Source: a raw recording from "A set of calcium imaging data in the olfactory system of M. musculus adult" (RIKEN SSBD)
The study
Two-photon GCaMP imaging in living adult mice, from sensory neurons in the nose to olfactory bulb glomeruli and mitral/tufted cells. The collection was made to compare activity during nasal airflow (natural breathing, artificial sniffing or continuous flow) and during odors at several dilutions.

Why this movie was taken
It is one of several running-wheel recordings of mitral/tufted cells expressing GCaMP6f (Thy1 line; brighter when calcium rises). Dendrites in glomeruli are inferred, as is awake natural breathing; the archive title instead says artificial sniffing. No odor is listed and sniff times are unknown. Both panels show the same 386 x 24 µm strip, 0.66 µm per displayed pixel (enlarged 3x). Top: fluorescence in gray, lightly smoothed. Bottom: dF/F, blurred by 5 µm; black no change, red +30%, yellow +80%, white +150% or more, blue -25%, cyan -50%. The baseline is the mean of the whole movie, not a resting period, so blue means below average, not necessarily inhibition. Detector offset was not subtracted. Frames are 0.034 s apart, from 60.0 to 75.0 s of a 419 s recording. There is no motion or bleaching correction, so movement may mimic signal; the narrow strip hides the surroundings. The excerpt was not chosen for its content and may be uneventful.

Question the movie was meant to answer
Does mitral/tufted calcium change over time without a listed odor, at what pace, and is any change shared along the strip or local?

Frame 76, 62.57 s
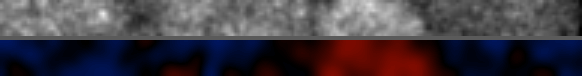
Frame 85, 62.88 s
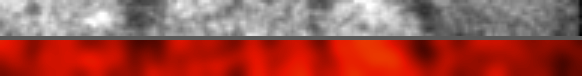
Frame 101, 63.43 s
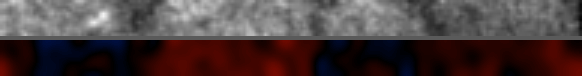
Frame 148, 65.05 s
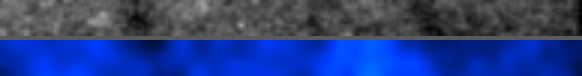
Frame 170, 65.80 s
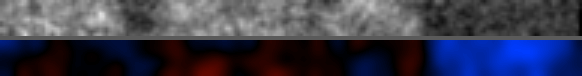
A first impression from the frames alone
One glomerulus leads out of every shared low in a two-step sequence: third first, brief fallback, then a pulse the others join. Seen: at all six lows the third recovers first or most, clearest at 62.54 and 67.69 s, when it is near or above average while its neighbours are still well below. It then slips back, and a pulse 0.17 to 0.28 s later recruits the others more strongly. The contrast ends at the third's borders. The fourth rises alongside it at 71.16 s, so exclusivity varies but the order does not. Known: sensory neurons can respond to airflow, and glomeruli differ in sensitivity and sniff phase. Inference: the first sniff after a pause may cross threshold mainly in the third and the next sniff in the rest, or inhibition may lift later elsewhere. Six of six makes chance unlikely, although these are one strip and 15 s.

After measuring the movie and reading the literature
One smell-map unit leads after shared activity lulls
In one 15-second recording from an awake mouse, one of four neighbouring units of the brain's smell map brightened first after all six shared dips, but it also led at about half to three quarters of ordinary dips, so its lead is mostly its usual timing and strength rather than a proven restart sequence.

The tests that would settle cause, nasal airflow and the remaining 404 s, cannot be run here, so only timing is shown.

Four neighbouring glomeruli of mitral/tufted dendrites dim together six times in 15 s. After 6 of 6 lows the third (G3) is first to rise by a fixed amount, 15 to 229 ms ahead. It rises 0.5 to 0.9 dF/F, slips back, and pulses again 172 to 275 ms later. The neighbours' share grows at that second pulse in 6 of 6 lows (p = 0.03), their absolute gain in 5 of 6 (paired p = 0.16). If each glomerulus is timed against its own half-rise, G3 leads only 4 of 6, because small rises of the fourth come first.

The lead is not peculiar to lows. G3 also leads 46 of 59 ordinary troughs. Because that trough list included G3 itself, I repeated it with the other three only: 35 of 51, 33 of 51 or 27 of 51 by rule. Only the rule scaled to each glomerulus's pulse size separates lows from ordinary troughs (p = 0.034, uncorrected). Far from the lows G3 leads the second glomerulus by 37 ms throughout, and its fast rhythm is the largest. The lows match gaps of 309 to 412 ms in a rhythm usually spaced 137 to 206 ms. Sniff pauses are my inference. An early, strong, fast glomerulus would appear first on resumption.

A modest remainder exists. The neighbours gain more from first to second pulse than in ordinary consecutive pulses (p = 0.02 to 0.03, with times independent of G3). The second pulse is itself ordinary; the first is low in the neighbours by one measure (p about 0.03) but not by two others (p = 0.14 and 0.08). At the first low the neighbours already rise strongly. A shallow first sniff would do the same.

Could the display have made it? The movie-mean baseline sets the blue and red colours, not the timing; clipping is 0.05% of pixels and lateral shift about 0.13 micrometre. Axial motion is not excluded. The 15 s excerpt limits it to six events in one animal's strip. Of three other movies, two have a frequent leader at lows and one has none; in the clearest, that region also leads 33 of 56 ordinary troughs. The two-step form was not evident there, by eye.

Nearest opened paper: PMC7378796, odor-free sniff-locking with distributed phases in awake mice. The likely source, Iwata et al. 2017, could not be read. What is left as new is a single-cycle example and an unproven weaker first pulse in neighbours.

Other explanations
Main causes other than ordinary lag and gain, together about 0.3: 
(a) Threshold or recruitment: first pulse mainly G3, neighbours restored on the next. For: share rises 6 of 6 (p = 0.03), gain p = 0.02-0.03 against ordinary pairs. Against: frame 73 reverses the absolute gain, paired p = 0.16, preceding interval does not predict selectivity (Spearman -0.14, p = 0.28), not evident in the other movies. About 0.15.
(b) A shallow first sniff and a deeper second one. Fits the same data; G3's equal amplitude on both (0.65 and 0.57) is weak evidence against unless G3 saturates. Needs nasal flow, not available. About 0.08.
(c) Later release from inhibition in the neighbours. Untested; blue only means below the movie mean. About 0.04.
(d) Movement, focus or display. Lateral motion, clipping and gamma were checked; axial motion cannot be. Glomerulus-bounded timing differences argue against it. About 0.03.

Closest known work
Nearest, opened in passages: PMC7378796. Same: awake mice, two-photon GCaMP6f, odor-free sniff-locking in input glomeruli and tufted/mitral cells, with distributed preferred phases and peak times. Differs: sniff-averaged, no exits from pauses, no pulse-by-pulse order between neighbours. Left as new: only one more single-cycle example, and an unproven weaker first pulse in neighbours.
PMC3610170, opened in passages: awake mitral/tufted calcium follows sniff bursts even in clean air; summed sniff responses with habituation predict odor-response traces. Differs: no leader sequence.
PMC6597857, opened in passages: inhalation-linked latency and duration vary among mitral/tufted cells. Differs: odor, 0.25 Hz artificial inhalation.
PMC13116878, opened in passages: glomerulus-specific basal activity partly driven by airflow. Differs: no sniff order.
PMC8059884, abstract only: variable onset latency of glutamate drive.
Iwata et al. 2017: not opened.

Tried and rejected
Could not be run, and needed for the claim: nasal pressure alignment, wheel data, the other 404 s, a calcium-insensitive reference, receptor-axon imaging. Rejected: lateral motion, single bright spot or border shift, clipping. Preceding interval does not predict selectivity. Linear kernel used G3-derived times and is only indicative. A check's recruitment p values are discarded for wrong trough assignment; a check replaces them. My first draft said the first pulse was not unusually selective; a check weakens that statement. Automatic pulse detection is poor on plateaus (frames 93, 199).

